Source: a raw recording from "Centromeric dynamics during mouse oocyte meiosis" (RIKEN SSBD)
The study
Confocal time-lapses of mouse oocytes in meiosis, on SUMO, PIAS ligases, Sgo2 and PP2A at centromeres, and on centromeric cohesion.

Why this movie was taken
It is one of several recordings of oocytes expressing dominant-negative PIAS tethered to kinetochores through CENP-C. Here the linker is, by its name, a cleavable Rec8 fragment (Rec8f); companion movies use a non-cleavable one (Rec8f(nc)). Left panel: fluorescence, maximum projection of 10 planes 2.6 µm apart, so depth is lost and overlapping chromosomes merge. Green is mNeonGreen on the fusion; magenta is H2B-mCherry (chromosomes). Right panel: transmitted light, middle plane only. 0.119 µm per pixel, 30 µm field; 147 frames about 6.02 min apart, 0 to 879 min. The stage at the first frame is not recorded and no treatment time is given. Whole-field jumps are probably microscope re-centring. Images are smoothed, gamma 0.8, with fixed contrast per channel, so weak green may be mostly background; bleaching is uncorrected. Five frames are missing and black. This recording was not chosen for what it shows and may be uneventful.
Question the movie was meant to answer (inferred from the record): how do the chromosomes and the tethered fusion's signal behave over time when the Rec8 linker is cleavable?

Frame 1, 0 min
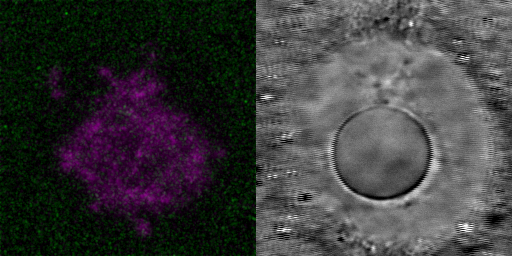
This is a fully grown mouse oocyte still in prophase I arrest, with its nucleus, the germinal vesicle, intact. The nucleus spans roughly 24 µm of smooth nucleoplasm within granular cytoplasm, and holds one sharply outlined nucleolus about 12 µm wide. H2B-mCherry shows chromatin gathered around the nucleolus with a few outlying clumps, close to the surrounded-nucleolus arrangement typical of oocytes competent to resume meiosis, though projection hides how complete that shell is.

In mouse oocytes generally, Cdk1 activation dissolves the nucleus and condenses 20 bivalents, which align on a spindle over several hours. At anaphase I, separase cleaves Rec8 cohesin along the arms; Sgo2–PP2A keeps pericentromeric Rec8 resistant, so sister chromatids stay paired until meiosis II. Core centromeric Rec8 is protected only until late telophase I [PMC8629431].

The fusion places dominant-negative PIAS at kinetochores through CENP-C, presumably to disturb local SUMO ligase activity. Its name, mNeonGreen-PIAS(dn)-Rec8f-CENP-C, puts mNeonGreen on the PIAS side of the linker, so cutting Rec8f should release both together and dim the centromeres. Whether separase can cut it so close to Sgo2–PP2A is the open question.

For now mNeonGreen gives only speckle inside and outside the nucleus, with no convincing centromeric foci. The fusion is probably scarce, perhaps newly expressed, or lost in background, so this frame cannot establish tethering.

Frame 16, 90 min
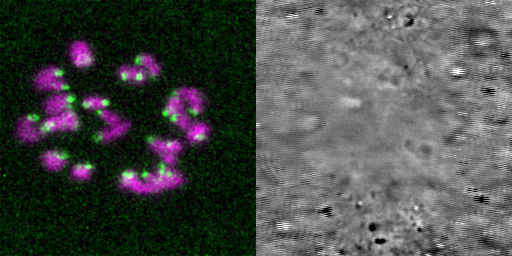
The oocyte has resumed meiosis and entered prometaphase I. The nuclear outline and a full-sized nucleolus are still present at 12 min, as chromatin strands sharpen; by 24 min the outline is gone, only a shrinking nucleolar remnant persists, and the chromosomes are drawn into a compact, brighter cluster. Nuclear breakdown therefore falls between these times, presumably driven by Cdk1; the remnant disappears by about 42 min.

The fusion now marks centromeres: discrete mNeonGreen foci are already present at 24 min and sit at chromosome ends, as expected for telocentric mouse chromosomes, so CENP-C targeting works. Whether breakdown gave it access, kinetochore maturation recruited it, or more was translated is unresolved.

By 60 min bivalents individualise, many with foci facing inward. The cluster then spreads, its long axis from about 19 to 23 µm, leaving a chromosome-poor centre. In other mouse oocytes a growing microtubule ball pushes chromosomes outward like this; here microtubules are unlabelled. At 90 min some bivalents carry foci at opposite ends, suggesting early stretching, but there is no metaphase plate. Persisting foci cannot yet test cleavage, as separase should still be inactive.

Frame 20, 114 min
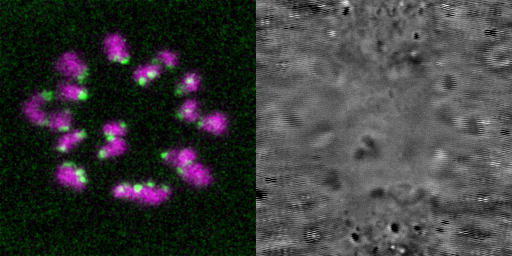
The oocyte is arranging its bivalents into what looks like the prometaphase belt described in other mouse oocytes, where chromosomes ring the equator of the forming spindle before they biorient. The ring widens only slightly, from about 23 to 24 µm at its longest, but it becomes better ordered. Merged groups along its edge resolve into shorter, more separate bivalents, and only two remain inside. A hollow shell seen in projection should place more chromosomes over the centre, so a belt viewed roughly along the spindle axis is likelier.

Most mNeonGreen-marked centromeres face inward with the arms outside, as if kinetochores contact the surface of a microtubule mass while forces on the arms push outward. The granule-poor centre in transmitted light fits this, though microtubules remain unlabelled. Both homologous centromeres of many bivalents share this inner side, so biorientation is not yet general, and the stretching I suggested at 90 min remains unproven. Foci persist, so tethering holds.

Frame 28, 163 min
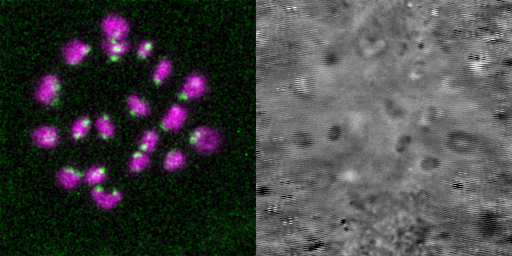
The oocyte remains in prometaphase; its chromosome array slowly turns while bivalents resolve from one another and lose the neat belt. From 114 to 163 min the set rotates by roughly 20° in one sense, through either the spindle or the whole oocyte. About 19 of the expected 20 bivalents can now be told apart in H2B-mCherry, as the merged row along the lower rim breaks into separate bivalents, with its most marked shift between 144 and 157 min. Several now lie inside the outline, which still spans about 23 µm, so the array redistributes without contracting into a plate.

Bivalents probably slide over the microtubule mass as attachments form and fail, but a tilt of the belt would also carry rim chromosomes across the projected centre. The fuller interior makes my end-on belt reading at 114 min less secure; a partly covered shell is again possible.

Rim centromeres still mostly face inward, including both centromeres of one U-shaped bivalent, while a few inner bivalents carry foci near opposite ends. Biorientation is therefore not general. mNeonGreen foci persist, somewhat weaker in places; bleaching or lost focus explains this more simply than early separase cleavage.

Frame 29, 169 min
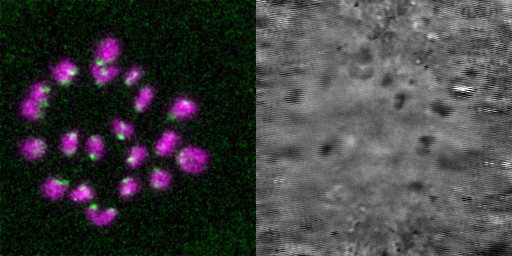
The oocyte stays in prometaphase, with its bivalents making small individual adjustments rather than congressing. The whole set moves about 2.6 µm together, most likely re-centring, and its span stays near 23 µm. Beyond that, bivalents shift by only about 1 µm: two inner ones whose centromeres had been nearly touching draw apart, and a thick body on the rim resolves into two lobes, probably two bivalents, bringing the H2B-mCherry count to the expected 20.

In transmitted light, several bivalents on one side come into the middle plane as the large one near them blurs. The array has therefore tilted or the focus has shifted, so part of this apparent rearrangement may come from depth.

Two inner bivalents keep mNeonGreen foci near opposite ends, but most do not, so biorientation remains partial. Foci brighten on some bivalents and fade on others. Such uneven change suggests kinetochores turning or changing depth, whereas separase cleavage should affect all of them.

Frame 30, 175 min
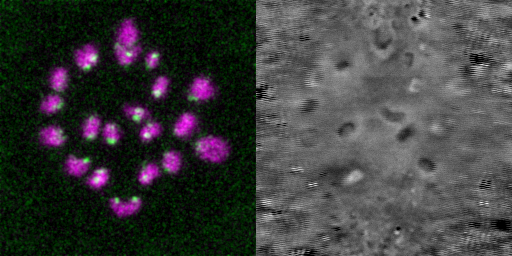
The oocyte remains in prometaphase, its bivalents still jostling singly with no move toward a plate. After a shared shift of about 3 µm, probably re-centring, most move 1 µm or less and the array still spans about 23 µm. The two-lobed body on the rim splits into separate bivalents, confirming it as two and keeping the H2B-mCherry count at 20. The two inner bivalents that had drawn apart part further, from about 4 to 5 µm between centres, while one of them closes on another inner neighbour by about 1 µm. It has changed partners, not returned, consistent with unstable attachments or tilting.

Several inner and rim bivalents appear together in the middle transmitted-light plane, which makes a covered shell less likely, though its depth of focus is unknown.

The U-shaped bivalent clearly shows both centromeres facing inward, not yet bioriented; a few others carry foci near opposite ends. Several mNeonGreen foci brighten, which bleaching cannot explain; changing depth or orientation probably can. The fusion remains at centromeres, with no sign of cleavage.

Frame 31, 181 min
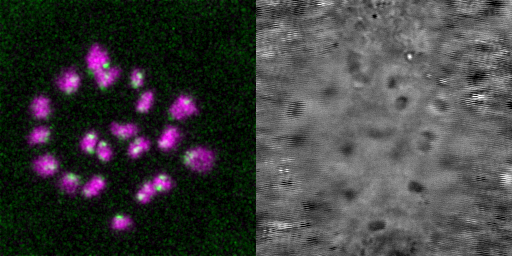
The oocyte remains in prometaphase, and its chromosome array appears to turn as a unit while individual bivalents keep adjusting. Apart from a shared shift of about 2.6 µm, bivalents on opposite sides of the array move in opposite directions, fitting a turn of roughly 7°. Rotation of the forming spindle or of the whole oocyte could cause this. Departures from the turn are mostly 1 µm or less, though a few bivalents move 1–2 µm. All 20 remain, spanning about 22 µm, with no plate.

The U-shaped bivalent now looks compact, its mNeonGreen signal still facing inward, so it has probably swung in depth rather than bioriented. Rim bivalents sharpen in the middle plane as some inner ones blur, weakening my case at 175 min against a covered shell.

Several bivalents, including one inner bivalent and two on the rim, now show opposed foci, perhaps early biorientation, while others dim. Changing orientation or depth explains this mix better than separase cleavage.

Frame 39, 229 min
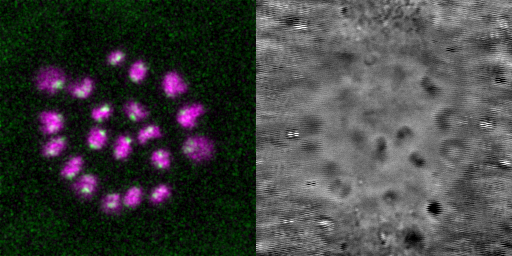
The oocyte remains in prometaphase I, turning its whole array while redistributing bivalents into a rounder, more evenly spaced set. From 181 to 229 min the set rotates by roughly 25° in the same sense as before, more than in any earlier interval. All 20 bivalents stay distinct in H2B-mCherry. One axis of the array shortens from about 22 to 18 µm by 199 min, mainly as an outlying bivalent rejoins the rim, while the widest span stays near 22–23 µm. Another bivalent leaves the rim for the interior between 181 and 199 min, and two paired inner ones separate from 205 min, leaving about six inside.

Kinetochores are probably still gaining and losing microtubule attachments. The rejoining bivalent is U-shaped at 199–205 min, both centromeres facing inward, so not bioriented. Several inner bivalents whose mNeonGreen foci look central at 211 min show opposed foci by 229 min, indicating turning or perhaps partial biorientation.

My earlier "no plate" needs a caveat: a loose plate seen face-on would also look like a filled disc, though the sideways-opposed foci argue against uniform alignment along the viewing axis. Foci persist, giving no sign of separase cleavage.

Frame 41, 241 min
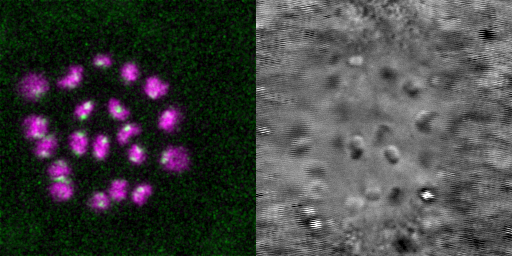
The oocyte remains in prometaphase I, turning bivalents in place rather than congressing them. After a shared shift of about 2 µm, probably re-centring, most bivalents move 1 µm or less, and all 20 still span about 20 µm, with six inside.

Centromeres reorient faster than the array changes. Two neighbouring rim bivalents, both with foci away from their shared border at 229 min, have mNeonGreen signal meeting at that border by 241 min. One inner bivalent straightens, then bends with its focus at the apex and both arms outward, so its two centromeres are probably together and not bioriented. Such turning within 6–12 min fits attachments still being made and lost. Another inner bivalent keeps opposed foci throughout.

At 235 min most inner and rim bivalents are visible together in the middle plane, favouring a fairly flat disc over a deep shell, within unknown focal depth. Foci persist without the coordinated loss expected if separase cleavage released mNeonGreen.

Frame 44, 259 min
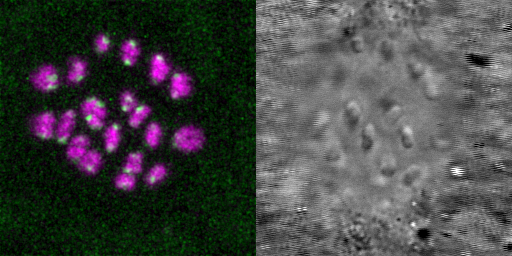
The oocyte remains in prometaphase I, with the array turning as a unit while individual bivalents keep exchanging neighbours. After a shared shift of about 2.5 µm, opposite rims move in opposite directions, fitting a turn of roughly 7°, by spindle or whole oocyte. The span holds near 20 µm, so no plate forms.

Local encounters are quick. Two rim bivalents that shared a centromeric border overlap at 253 min and separate by 259 min, their foci rearranged. Two inner ones meet end to end by 247 min, then overlap in one broad body with several foci; counting it as two keeps the total at 20.

More bivalents now carry mNeonGreen at opposite ends, including two upper-rim ones since 247 min and an elongated one on the opposite rim. Several lie roughly parallel, probably early biorientation along a spindle axis in the image plane, which weakens the face-on plate alternative from 229 min. Foci persist, with no sign of separase cleavage.

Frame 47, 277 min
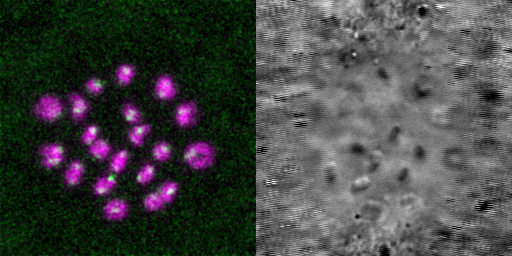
The oocyte remains in prometaphase I, with no plate forming. After a shared shift of about 3 µm, probably re-centring, opposite sides of the array again move oppositely, fitting a partial turn. Bivalents on the lower rim travel another 1–2 µm or more, so they also move independently, presumably along microtubules.

The broad inner body separates into two by 271 min, confirming the count of 20. A crowded rim pair comes apart by 265 min, while another bivalent leaves its inner neighbour and joins one on the rim, keeping the span near 21 µm.

At 265 min an upper-rim bivalent has clear mNeonGreen foci at both ends, but by 277 min it and its neighbour look rounder, with foci nearer their centres. They have probably tilted toward the viewing axis or lost attachments, so stable in-plane biorientation, which I favoured at 259 min, now looks less secure. Several lower bivalents stay obliquely parallel, one with opposed foci. Centromeric signal persists, with no sign of separase cleavage.

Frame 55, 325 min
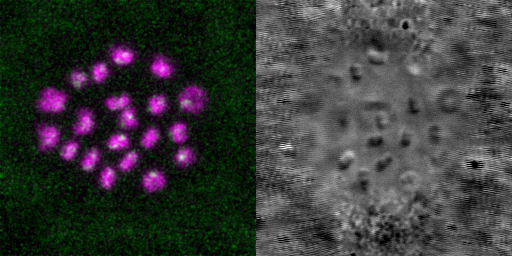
The oocyte remains in prometaphase I about five hours after nuclear breakdown, its array turning as a unit while bivalents adjust within it. After shared shifts, opposite sides move in one consistent rotational sense, roughly 25–30° in all, nearly all of it in two bursts of about 15° each, at 295–301 and 307–313 min, with little net turn between. Either the spindle or the whole oocyte could be turning. All 20 bivalents remain, spanning about 20 µm, with no edge-on plate. Most now appear together in the middle transmitted-light plane, so a fairly flat, face-on disc remains possible.

The lower-rim pair overlaps at 283 min and later separates, whereas two central bivalents stay neighbours throughout. Two inner bivalents show opposed mNeonGreen foci at 295 min, but this arrangement is not maintained across the array. A ring-shaped rim bivalent, probably joined by two crossovers, keeps its visible foci toward the inner side, so it is probably not bioriented.

Foci look fainter at 325 min than at 319 min, but homologs remain joined; focus or orientation is likelier than separase cleavage.

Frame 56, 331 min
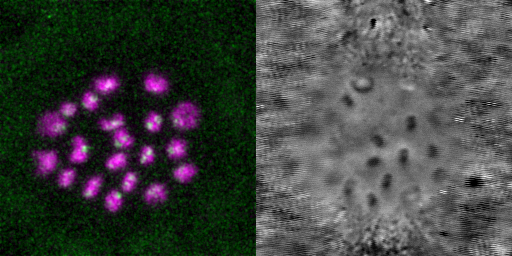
The oocyte remains in prometaphase I, still turning its array as a unit, and its centromeric signal has recovered. After a shared shift of about 2.6 µm, probably re-centring, opposite sides move oppositely, continuing the earlier rotation by roughly 5°. Most bivalents otherwise keep their neighbours; all 20 remain, spanning about 19–20 µm, with no edge-on plate.

The mNeonGreen foci that looked faint at 325 min are distinct again, supporting focus or orientation rather than loss through separase cleavage. At least two inner bivalents with diffuse signal now carry paired foci near opposite ends, their axes roughly parallel. This probably reflects homologous kinetochores turning into view, perhaps partial biorientation, although inner bivalents also sharpen in the middle plane, so focus contributes.

Another inner bivalent has one bright focus projecting from its waist, with chromatin on either side. Its centromeres may lie together there, or one may be pulled sideways by microtubules. The ring-shaped rim bivalent keeps its weaker foci inward, so biorientation is still not general.

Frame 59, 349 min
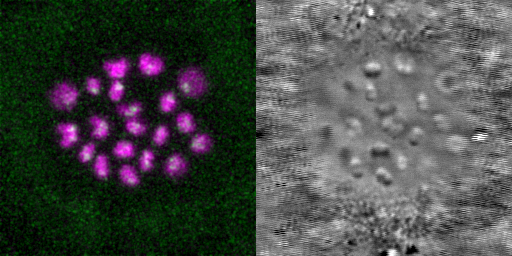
The oocyte remains in prometaphase I, but its collective turn has paused while bivalents rearrange along the upper rim. After a shared shift of about 3 µm, probably re-centring, no consistent rotation remains. One rim bivalent closes on its neighbour, narrowing the gap from about 5.8 to 4 µm, while two others slide 1–2 µm the opposite way, one passing inside its neighbour. Such opposing motion fits bivalents being moved individually, presumably by microtubules. All 20 remain, spanning about 19 µm, without an edge-on plate.

The inner bivalents that carried paired mNeonGreen foci at 331 min no longer show them clearly, so that biorientation was transient or they have tilted. The bivalent with the projecting waist focus rounds up, then bends again with its signal still facing inward, and its rim neighbour adopts a similar form; neither looks bioriented. Bivalents change contrast in the middle plane, so a focus change probably contributes to the fainter foci. Homologs stay joined, giving no sign of separase activity.

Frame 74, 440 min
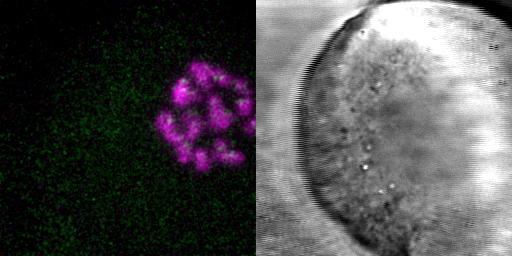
The oocyte biorients its bivalents, passes through anaphase I and sends one homolog set into its first polar body. From 349 to 421 min the array narrows from about 19 to 13 µm in one direction while lengthening to about 18 µm, as a broad metaphase plate turns from face-on toward edge-on. Bivalents elongate in parallel, with mNeonGreen foci along opposite edges, as expected when kinetochores pull homologs that chiasmata still hold. My prometaphase calls up to 349 min probably underestimated alignment, because a face-on plate hid this stretching in depth.

Anaphase I falls between 421 and 427 min. H2B-mCherry then shows two sets of nearly equal signal with centres about 15 µm apart, foci mostly leading outward, and two bodies trailing one set. Resolution of the chiasmata implies that separase has cut Rec8 on the arms. At 433 min one set lies within a rounded outgrowth while its partner fades out of the imaged depth; by 440 min the recorded set forms a 13 µm ring inside a small, rounded polar body.

Foci fall to about half their metaphase contrast by 440 min, more than H2B-mCherry dims, as partial cleavage of the linker would predict. Field and depth change at the same moment, however, and oocytes carrying the non-cleavable linker also dip here, so cleavage is not proven.

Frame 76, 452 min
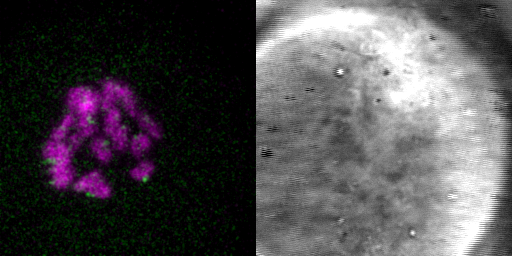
The first polar body holds its homolog set as an open ring, with the oocyte's own set now out of view. The H2B-mCherry ring with internal chromatin widens slightly, from about 13 to 15 µm, and its lower rim opens into separate bodies, so the dyads loosen and do not fuse into a telophase mass. Total H2B-mCherry is roughly 60% of its metaphase value, as expected for one of two sets given overlap in projection.

The cell outline in the middle plane is about 30 µm across, a large first polar body and far below the usual 70–80 µm of a mouse oocyte. Its diffuse mNeonGreen is much weaker than in the oocyte at metaphase, so the lower background belongs to this compartment or its depth and need not reflect bleaching.

mNeonGreen foci sharpen at several chromosome tips, especially on the outer edge, and remain near half their late-metaphase contrast. Some tagged fusion therefore stays at centromeres after anaphase I. Uncut linker would explain this, as would newly loaded fusion once separase activity falls; the foci alone cannot distinguish them.

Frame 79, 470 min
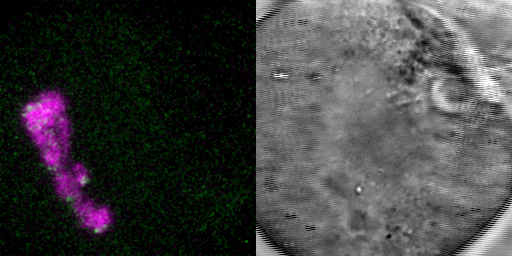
The first polar body turns its chromosome set edge-on: the ring of nearly 15 µm becomes a slender bar by 464 min, about 17 µm long and 6–7 µm wide. By 470 min the bar reaches about 18 µm, tilts by about another 10° and narrows along its lower half, while one chromosome body lying beside it moves closer. A flat sheet of dyads turning with the polar body would look like this; some gathering onto a spindle of its own is possible, but microtubules are unlabelled.

mNeonGreen foci, mainly at the bar's ends and on the side body, form no two opposed rows, as expected for one homolog set after anaphase I and not for stretched bivalents. They hold roughly the contrast seen just after division, so no further coordinated loss occurs.

The chromatin stays compact, with no sign of a nucleus reforming, as in the direct passage from meiosis I to II. A roughly 5 µm round structure appears near a flattened stretch of the polar body's margin. It carries no H2B-mCherry and remains unidentified; a remnant of the division site is one possibility.

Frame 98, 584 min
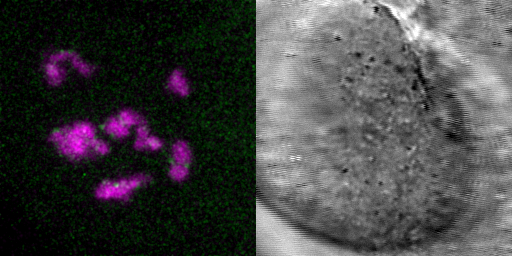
The first polar body loses its ordered chromosome array. The edge-on bar thins and lengthens from about 18 to 21 µm by 488 min, breaks across by 494 min, opens a gap of 3–4 µm by 506 min, then fragments. By 566–584 min, H2B-mCherry marks roughly seven separate bodies or clusters scattered across about 19 µm, one of them arched. An end-to-end break that yields no two parallel sheets is not a second anaphase; a weak or collapsing polar-body spindle would let dyads drift apart like this.

This disorder says little about cohesion in the oocyte. Polar-body chromosomes also scatter in companion recordings, including one with the non-cleavable linker, so the cleavable linker is not needed for it. At 494–500 and 530–542 min chromatin briefly enters the field beyond the polar body's margin, by 536 min with brighter diffuse mNeonGreen around it: probably the oocyte with its own set.

Foci are clear at 488–500 min and fall to about half that contrast by 566–590 min, while H2B-mCherry dims less. Chromosomes spreading in depth and bleaching may account for much of this; with foci still detectable, it is not a complete release of the fusion.

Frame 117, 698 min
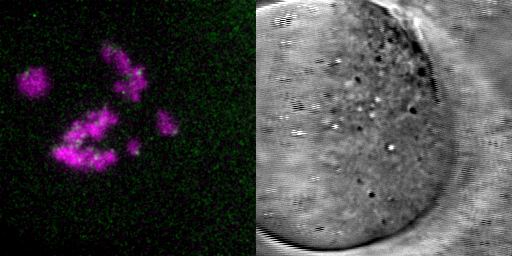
The first polar body regathers part of its scattered chromosome set. The three largest clusters close up by 620–638 min into one mass, which H2B-mCherry shows as a horseshoe about 8–9 µm long by 680–698 min. A small body detaches from its lower arm by 662 min. Several loose bodies align on the open side, then most bunch into a separate group, and the arched body stays apart and compacts into a ball about 4 µm wide. Residual microtubules probably still move these chromosomes; the horseshoe could be a partial plate around a small spindle, but a collapsed clump would look similar. From about 660 min the whole arrangement also begins to turn together, by roughly 20°.

mNeonGreen foci reappear clearly, their contrast rising by about half or more from the low near 566–602 min, so their sparseness then was not permanent loss. Better focus contributes as the chromosomes gather, while fresh loading of fusion onto CENP-C sites is also possible.

Some loose bodies carry foci mainly at one tip, as expected for dyads after homolog separation, or for single chromatids if sister cohesion has failed; the projection does not resolve which. Foci regained this long after anaphase I cannot show whether the linker was cut then.

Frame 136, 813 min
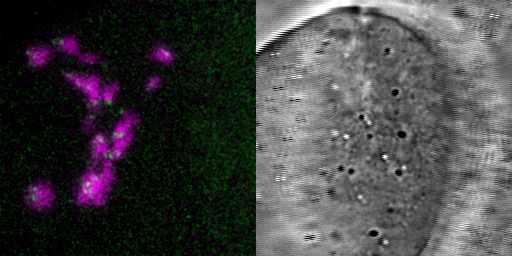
The first polar body loses the horseshoe again, so the partial plate I suggested at 698 min was at best transient. Its upper arm breaks into separate bodies by 735 min, and its lower arm swings upward and separates as a rod by 777 min. H2B-mCherry then shows a broken column of about 19 µm, which changes more slowly to 813 min.

Much of this is collective: the arms, isolated ball and loose pair all turn in the same sense, by roughly 55°. A notch in the cell margin seems to follow, favouring rotation of the whole polar body. The opening of gaps needs additional forces, probably microtubules pulling chromosomes without a stable plate. The ball dims at 716–735 min and returns, probably by leaving and re-entering the imaged depth.

The chromatin mostly stays compact, with no nucleus reforming, suggesting that the polar body keeps an M-phase-like state. mNeonGreen foci persist at tips and beside gaps, with contrast held or slightly raised since 698 min, as expected for centromeres of separated homologs or chromatids. They show that fusion occupies these sites now, without telling uncut molecules from newly loaded ones.

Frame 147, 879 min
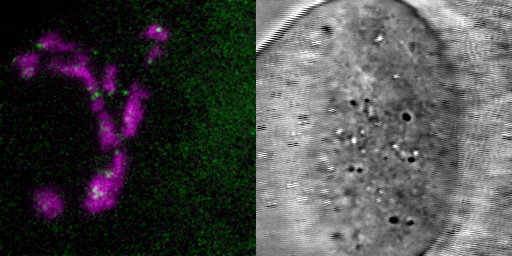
The first polar body ends the recording with its chromosomes still scattered, now drawn into a longer, thinner chain and not gathered onto a plate. The whole set turns slowly together by roughly 10°, while the column stretches from about 19 to 21 µm. The side rod moves about 3 µm farther from the large lower mass, and by 855 min the upper body has lengthened into a bent arm. Microtubules probably still pull these chromosomes unevenly, although tilt could add apparent length.

mNeonGreen foci remain at tapering tips and in chromatin-poor gaps, including the end of a strand drawn from the lower mass, as expected for centromeres pulled ahead of their arms. The diffuse signal that rises away from the chromosomes lies beyond the polar body's margin, in the adjoining cytoplasm that is probably the oocyte; it is not fusion released from these centromeres.

The isolated ball stays about 6 µm from the lower mass. Compact chromatin and no reformed nucleus still suggest an M-phase-like polar body. Its centromeres keep tagged fusion more than seven hours after anaphase I, but its oocyte sister set, where the tether was meant to act, is not recorded.

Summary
The oocyte starts in prophase I with its nucleus intact, then breaks it down between 12 and 24 min; centromeric mNeonGreen foci are already present at 24 min. Twenty bivalents resolve by about 169 min, first in a ring with most centromeres facing inward. Through 349 min they turn, exchange neighbours and sometimes stretch, as if kinetochore attachments form and fail, though a face-on plate may have hidden some alignment. By 397–421 min bivalents lie elongated in parallel with opposed foci on a metaphase I plate.

Anaphase I is caught at 427 min: two sets of nearly equal H2B-mCherry signal, about 15 µm apart. By 433–440 min one set lies in the first polar body, which the recording follows from then on, while the oocyte's own set leaves view. The polar-body set passes from a ring (440–452 min) to a bar (464–488 min), breaks from 494 min, scatters, partly regathers by 638–698 min and disperses again, still compact at 879 min.

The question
This movie answers it partly. The fusion marks centromeres from 24 min to the end. Foci contrast falls by about 45% from early prometaphase (about 70 min) to metaphase, but non-cleavable companions fade similarly, so this is not early cleavage; bleaching is the simplest cause.

At anaphase I foci lose roughly half their remaining contrast within 20 min, more than H2B-mCherry dims. By the fusion's name, mNeonGreen sits on the PIAS side of Rec8f, so cleavage should produce such a loss. Yet two non-cleavable oocytes also dip at this step, recovering to about 65–85% of metaphase contrast, against about 60% here. Depth changes, the move into the polar body and so few oocytes make that difference only suggestive. Residual foci may be uncut fusion or newly loaded molecules. The oocyte's meiosis II centromeres, the most relevant site, are not recorded.

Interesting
1. Foci fall at anaphase I without vanishing, dim again by 566–590 min, then recover. Partial separase cleavage followed by reloading would fit, but so would depth and bleaching. Core centromeric Rec8 is itself protected until late telophase I [PMC8629431], so the linker might be cut late. Confidence: low. Test: measure summed centromere signal against a second CENP-C tag in both linkers, with translation blocked after anaphase.

2. The late scattering belongs to the first polar body, not to the oocyte. The small cell outline, reduced H2B-mCherry and chromatin seen beyond the margin agree (high confidence). Polar bodies scatter their chromosomes with either linker, so this is no sign of an oocyte cohesion defect; its cause, perhaps a failing spindle, is unknown. Test: label microtubules in polar bodies and image the oocyte's set in parallel.

3. The bivalent array turns mostly in one sense, about 100° in all between 114 and 331 min, including two bursts of about 15° at 295–301 and 307–313 min. The spindle may rotate within the cytoplasm, or the oocyte may roll. The motion is real, its source uncertain. Test: label microtubules and cortical landmarks, then perturb actin or immobilise the oocyte.

